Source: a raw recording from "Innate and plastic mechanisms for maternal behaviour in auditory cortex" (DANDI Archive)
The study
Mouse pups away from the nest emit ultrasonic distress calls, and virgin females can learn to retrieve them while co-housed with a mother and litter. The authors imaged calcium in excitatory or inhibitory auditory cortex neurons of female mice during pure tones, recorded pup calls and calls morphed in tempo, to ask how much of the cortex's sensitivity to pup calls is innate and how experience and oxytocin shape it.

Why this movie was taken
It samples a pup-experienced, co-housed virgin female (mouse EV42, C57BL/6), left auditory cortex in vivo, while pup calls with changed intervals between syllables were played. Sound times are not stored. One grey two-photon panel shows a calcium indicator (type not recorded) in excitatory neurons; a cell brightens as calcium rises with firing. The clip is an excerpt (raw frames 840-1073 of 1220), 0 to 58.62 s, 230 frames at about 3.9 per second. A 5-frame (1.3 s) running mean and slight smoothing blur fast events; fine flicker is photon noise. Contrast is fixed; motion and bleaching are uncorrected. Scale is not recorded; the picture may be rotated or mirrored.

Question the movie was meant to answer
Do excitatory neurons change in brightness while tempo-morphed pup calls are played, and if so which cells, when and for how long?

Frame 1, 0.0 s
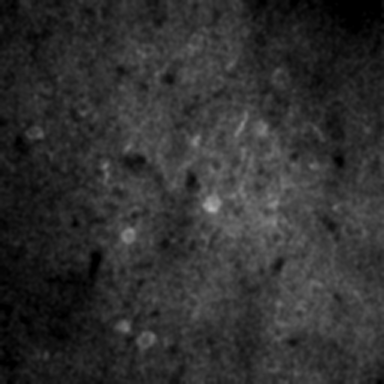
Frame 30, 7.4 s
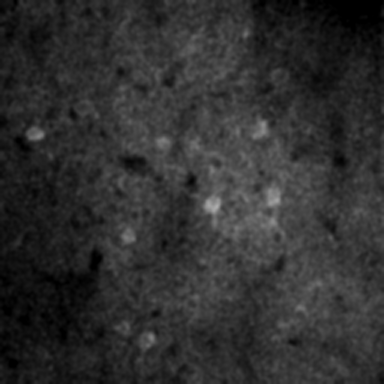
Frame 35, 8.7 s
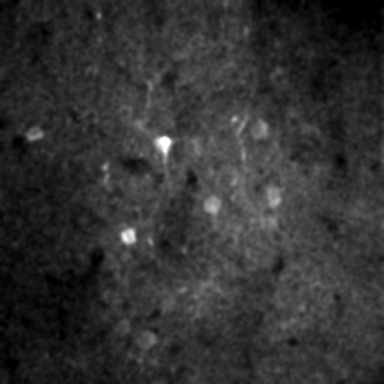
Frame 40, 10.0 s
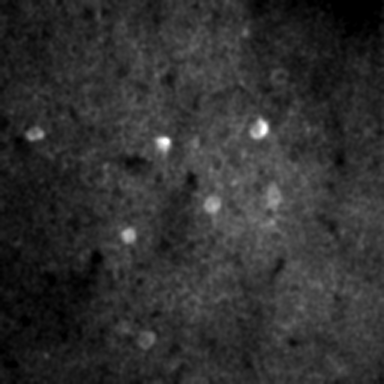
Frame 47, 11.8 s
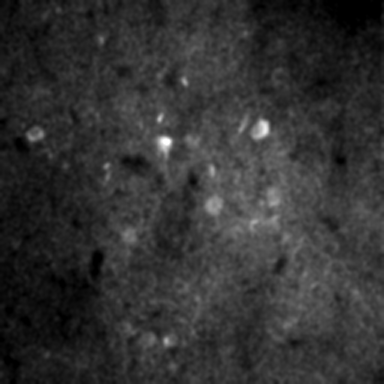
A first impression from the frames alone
The dominant ensemble changes at about 38-40 s and does not change back. Seen: the pear-shaped cell is one of the strongest neurons from 8 to 26 s but responds only weakly afterwards (near 39, 41.5 and 45 s). The ring near the upper edge is essentially invisible for 40 s and then brightens repeatedly to 53.5 s, and the central cell bursts only at 39.4 and 43 s. Inference: this is a switch in which cells are available, beyond wave-to-wave variation. A change of call tempo, adaptation of the pear cell, a brain-state change or a slow depth drift could each produce it.

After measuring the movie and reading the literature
Different neurons take turns; no lasting switch shown
Over one minute, one brain cell fires strongly early and a few others fire mainly after 38 seconds, when overall activity also rises, but several of the new cells fall silent again before the clip ends and neither of two other recordings of the same mouse repeats the exchange, so ordinary turnover in which cells join each burst is the likelier reading.

The question is whether the neurons that dominate this minute are replaced at 38-40 s and stay replaced. The deciding test, alignment to sound times over the whole recording, cannot be run, so cause is untested.

Seen: the pear-shaped neuron gives three large events by 24 s and about half that height, or less, afterwards; its early peaks are clipped by the display range. The upper ring is weak until 41 s, then has four clear events. The central neuron fires only at 40 and 44 s. Focus drift does not explain this: resting structure and baselines stay close across 38 s.

Some results favour the first reader. Total activity is 2.4 times higher after 38 s, with 9 of 12 cells up and 2 of 12 down (nominal p 0.004 to 0.009). Wave shuffling gives p 0.02-0.03 at 38 s with short segments, but 0.16 with long ones. Pear does not return before the clip ends, and the last bursts do not resemble the early ones.

Others speak against a lasting switch. The make-up of activity, apart from its amount, changes most near 20 s; the four-cell test favouring 38.7 s is matched by chance in 21% of shuffles. Central and L2, two of the late cells, are quiet again from 46 s and the ring by 57 s, while bottom-left and spindle stay active. The closing pattern is intermediate: closest to 26-37 s (r 0.56), then 46.6-52 s (0.46).

In 0 of 2 further recordings of the same cells does the pear-then-ring exchange repeat. All three cells fire in other orders, with silences of up to 52 s. A rise in most cells at 38 s appears in one of these clips too (10 of 12 cells), though sliding all cells together matches its size 18% of the time.

What recurs is a partner: pear and br2 coincide in 8 of 11 pear events over three clips. Central and L2 also pair, but on one shared event per clip.

The likelier reading, about 75%, is ordinary turnover of sparse groups plus a livelier period from 38 s. This resembles PMC12685297, which notes that repeats of one sound activate different auditory cortex ensembles. Nothing new in kind remains. A sound- or arousal-driven change is not excluded. The record mentions no switch and the paper could not be opened. The claim covers twelve cells in one mouse; a 60 s excerpt cannot show permanence either way.

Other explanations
1. A new call type or tempo near 38 s recruits a call-tuned group. For: many cells start together at 38-40 s; the session name suggests several stimuli (reading inferred). Against: central and L2 stop by 46 s; ring, central and pear all fire in the prototype-call recording too. As a sustained, stimulus-driven switch, about 8%. A single sound starting the burst is possible and untestable.
2. Arousal or movement change. For: 9 of 12 cells rise, total 2.4 times higher. Against: pear and br2 fall; no jump in image shift at 38 s. As cause of the whole pattern, about 13%; it may also be part of the leading explanation.
3. Adaptation of the pear cell. For: it stays weak to the end. Against: full-size responses at 9, 12 and 24 s, then weak ones after about 11 s of rest; it cannot explain the ring. About 3%.
4. Depth drift, bleaching or display. For: similarity between rests does fall a little with time (lowest 0.76-0.77). Against: baselines and dark spots stable, shifts small, one fixed contrast. About 1%.

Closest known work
Nearest opened: PMC12685297 (passages). It states, citing earlier work, that repeats of the same sound in auditory cortex activate different ensembles, with high trial-to-trial variability. Same: sparse co-active auditory cortex cells whose membership changes between events. Differs: pure tones with known times, and holography. Left as new: only that such turnover appears during pup-call playback in one experienced virgin; no new kind of result.
PMC8376248 (opened, passages): visual cortex ensembles, stable or transient, the stable ones keeping about 68% of neurons over weeks. Same: recurring groups with flexible members. Differs: other area, days instead of seconds.
PMC8387235 (opened, passages): pup-call responses rise across days of co-housing. Other timescale.
PMC6737089 (abstract opening only): population avalanches in mouse auditory cortex.
PMC4697675 (abstract opening only): cites local activity falling into few discrete states by sound; closest to a true switch.

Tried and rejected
Depth, registration and resting baseline: no step large enough. Change-point scan, hand-picked cells: p 0.08, maximum at 19.7 s. Wave shuffling of the scan maximum: p 0.0003-0.0025 with short segments, 0.04 with 7 long ones; it speaks for non-random order, but about 20 s, not 38 s. Automatic cells: circular-shift p 0.08 in this clip, 0.008 in rec_15980587 and 0.03 in rec_15981092, 0.17-0.96 in the rest; with hand-picked cells rec_15980587 gives 0.89, so the scan is neither specific nor robust. One-sided cells: this clip has the most balanced split near the stated time, 2 early-only and 3 late-only at 37.9 s, for the reader; rec_15980587 has 2 and 11 at 15.4 s, the others at most 1 on one side.
An idea that small groups in general are recruited as units was narrowed to two pairs after a check.
Raw data handling: the 5-frame mean blurs timing by about 1.3 s and cannot create a change over tens of seconds. Clipping at the display maximum flattens pear and central peaks. The excerpt matters most: 'silent for 40 s' and 'does not change back' depend on seeing 60 s of about 312 s (1220 frames at 3.9 per second). One imaging plane; cells out of it are unseen.

